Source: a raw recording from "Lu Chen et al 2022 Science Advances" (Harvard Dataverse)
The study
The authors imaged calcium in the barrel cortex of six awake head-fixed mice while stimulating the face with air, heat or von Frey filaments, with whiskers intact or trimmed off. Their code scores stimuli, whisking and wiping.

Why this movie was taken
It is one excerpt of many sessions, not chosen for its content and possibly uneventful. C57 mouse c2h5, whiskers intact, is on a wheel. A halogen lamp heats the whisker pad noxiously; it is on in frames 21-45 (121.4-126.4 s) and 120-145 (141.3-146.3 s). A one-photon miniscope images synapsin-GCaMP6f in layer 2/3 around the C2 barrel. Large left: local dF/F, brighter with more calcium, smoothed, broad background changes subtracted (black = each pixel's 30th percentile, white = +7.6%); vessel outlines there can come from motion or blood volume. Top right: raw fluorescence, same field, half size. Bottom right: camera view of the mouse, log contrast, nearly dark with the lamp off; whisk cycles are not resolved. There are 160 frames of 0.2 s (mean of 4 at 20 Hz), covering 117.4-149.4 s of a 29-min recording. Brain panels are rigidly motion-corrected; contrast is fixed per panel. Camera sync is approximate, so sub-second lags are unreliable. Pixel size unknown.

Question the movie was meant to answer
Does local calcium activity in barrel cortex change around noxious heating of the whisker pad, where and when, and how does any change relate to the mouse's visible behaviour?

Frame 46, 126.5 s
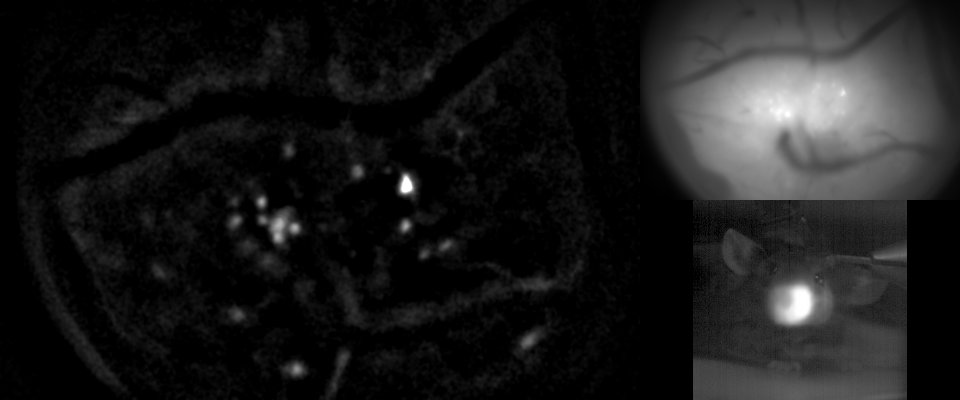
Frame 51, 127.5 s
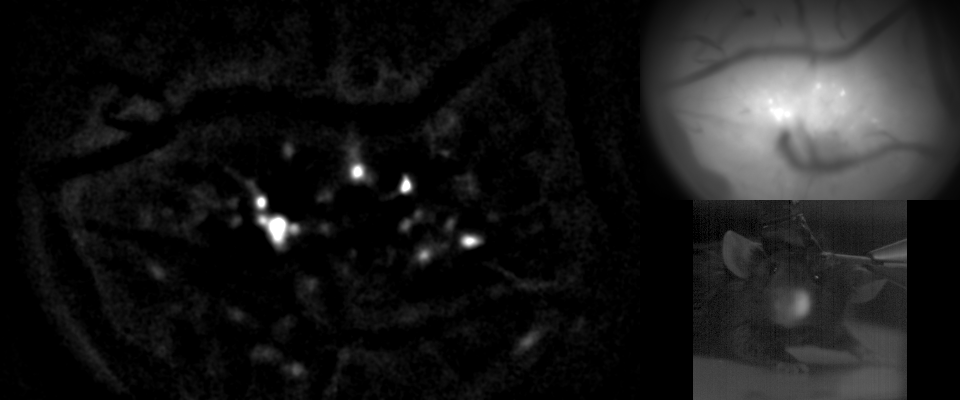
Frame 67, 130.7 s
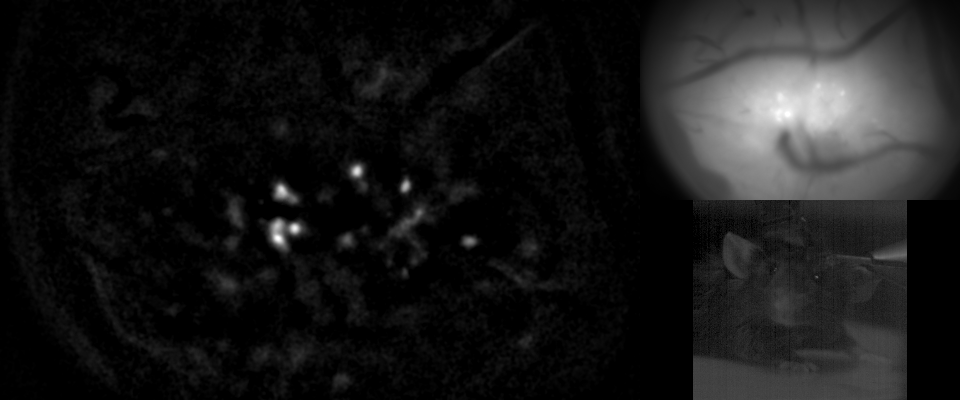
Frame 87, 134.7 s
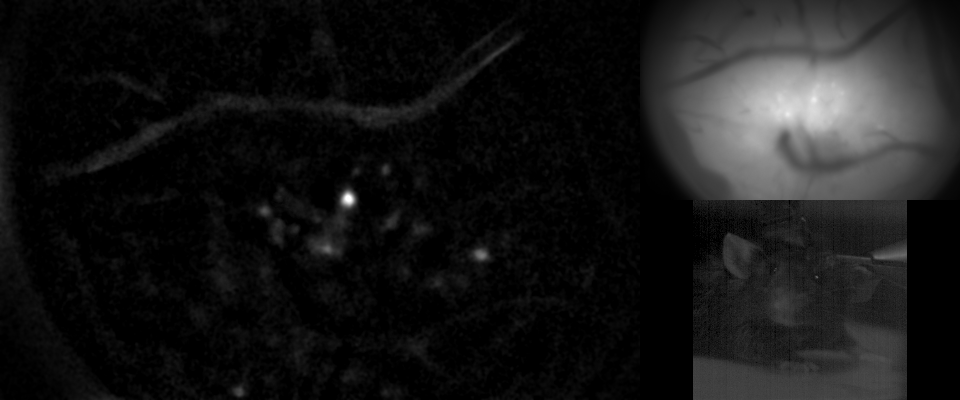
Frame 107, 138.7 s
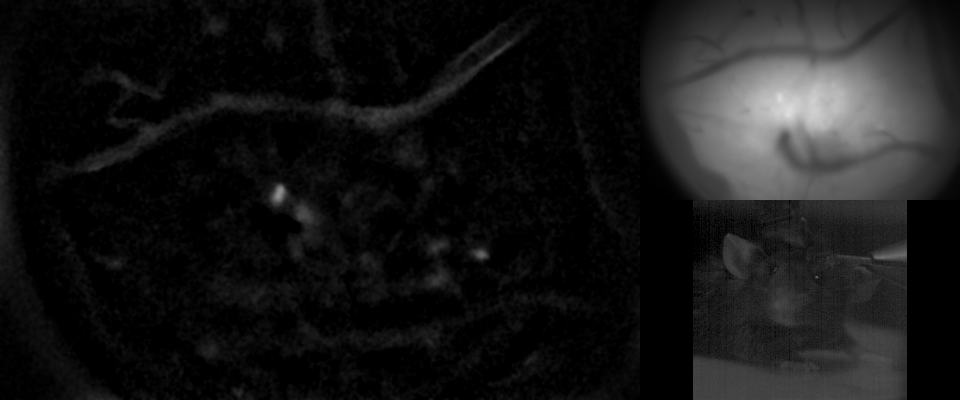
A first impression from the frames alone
A tight cluster fires about 1 s after both lamp-offs, although running had begun at very different times. Seen: the cluster dominates near 127.3 s and again at 147.4-147.6 s, each about 1 s after the lamp starts to go off (notes report a pattern correlation of 0.94). Stepping began about 5 s before the first event and only about 1 s before the second, so lamp-off aligns the two events better than step onset does. Inference: this could be a heat-offset or skin-cooling response, a light-offset response or relief-related arousal. Against it, three members of the cluster lit at about 141-142 s after unheated movement and lamp onset, so movement alone may recruit part of it. With two lamp-offs, coincidence is possible.

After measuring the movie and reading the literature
Cell cluster surges after both lamp-offs, cause untested
A small group of bright cells in a mouse's whisker cortex surged about a second after a heat lamp went off, both times in one recording, but the mouse was also running both times and the cells were already partly active beforehand, so two trials cannot say whether lamp-off, running or chance set the timing.

What cannot be tested comes first: this excerpt holds two lamp-offs, and no session-wide alignment, sham light, skin temperature or running speed was available. The cause therefore stays open.

Seen: a tight cluster surges after 2 of 2 lamp-offs. Its dominant source climbs from frame 48 and from frame 148, each about 0.8 s after the glow starts to fall. Raw fluorescence minus a local ring shows the same, and the patterns at frames 51 and 151 correlate at 0.94, or 0.90 with the dominant source masked. Three of 45 merged sources, all neighbours, repeat (p about 0.01, uncorrected).

The processing is unlikely to have made the surges, because the raw panel shows them. The dF/F baseline and background subtraction do shape apparent size, clipping hides true peaks, 0.2 s averaging limits lags, and one-photon scatter may exaggerate how tightly neighbours fire together. The excerpt, two of many heat trials, is what most permits coincidence.

The cluster was not silent before lamp-off. It was active from about frame 33 under the lamp while the mouse ran, and by frame 43 resembled its later peak at 0.86. Five of five detected events of the dominant source, and 25 of 28 in five cluster sources, fall in moving frames (68 of 160; p 0.04). Adding one more nearby source, mostly active when still, makes this 27 of 34. One window drawn from each run repeats as well in 19% of pairs. The second lamp-off coincides with run onset.

Several results go against a pure running account. Stepping before the second lamp-on raised the dominant source only to 34. The first surge is 22-25 frames into the run. In the same mouse with whiskers trimmed and paws looking still, two cluster members rise 0.6-1.0 s after fade start, but a different one at each lamp-off, and the dominant source at neither. In c2h4 trimmed, 4 of 113 scattered sources rise soon after both lamp-offs, more than in any of 500 shifts. Across 6 movies and 8 windows this is uncorrected, but a weak lamp-off effect is not excluded.

I give running-linked activity with coincidental or behaviour-mediated alignment about 55%, for this movie only. The nearest paper opened shows running raises layer 2/3 barrel-cortex activity for seconds (PMC6565743). S1 represents forepaw cooling (PMC9946826), while few barrel-field layer 2/3 cells respond to whisker-pad heat (PMC9243138). What is left as new is the 2-of-2 timing in one cluster of one mouse. The source paper was not found.

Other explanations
Heat-offset or cooling response: about 15%. For: same 0.8 s lag, 2 of 2; 3 of 45 sources, p about 0.01. S1 represents forepaw cooling (PMC9946826). In the same mouse trimmed, with paws looking still, l rises at f47 after the first lamp-off (30 to 113 to 166) and r at f148 after the second (7 to 59 to 172), 3 and 5 frames after fade start. Against: a different member each time there, and D rises at neither; cluster active before lamp-off here; window and cluster picked after seeing the data.
Light-offset, sound or relief arousal: about 15%. For: as above, and the 4 of 113 sources in c2h4 trimmed; lamp-off may itself have started the second run. Against: no field-wide burst here (20 and 14 events after the 50%-glow off time in 7 frames, 17 and 15 in the 10 before).
Delayed heat response, alone or combined with running: about 10%. For: all D events are lamp-linked. Against alone: D fell from 122 to 18 through the still heated period (f122-143).
Imaging artefact: under 5%. Against: discrete sources above a ring in raw, slow decay, D at 0 at first lamp-on. Scatter from D may inflate its nearest neighbours.

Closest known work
Nearest: PMC6565743 (opened, passages): running with whisking raises L2/3 barrel-cortex calcium without touch; about a third of L2/3 neurons increase at run onset, for seconds. Same: running-linked L2/3 activity. Differs: no heat or lamp-off. Left as new: only the 2-of-2 timing after lamp-off in one cluster of one mouse.
PMC9243138 (opened, passages): few barrel-field L2/3 neurons respond to noxious heat on the whisker pad. Differs: electrophysiology; no offset response in the passages read.
PMC9946826 (opened, passages): S1 represents cool, not warm, for the forepaw. Differs: innocuous temperatures, other body part.
PMC10278990 (listing only, not opened): neuronal calcium in somatosensory cortex rises during locomotion.

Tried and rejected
A first count of raw local maxima gave 13 of 80 repeating sources; rejected because the saturated blob split into many peaks. Merged: 3 of 45. My first cross-movie count used a late off time (50-97% of a saturated glow) and missed the c2h4 trimmed repeats; redone from fade start with eight windows. Plain camera differencing was dominated by lamp steps; replaced by high-pass frame correlation and checked by eye. My earlier statement that the same position is simply dim after both lamp-offs in the trimmed session holds for D only; l and r rise once each. The windows, sources and hand-scored movement bounds are post hoc; p values are uncorrected for 8 windows and 6 movies. Cross-session matching rests on two registrations differing by about 2 pixels.

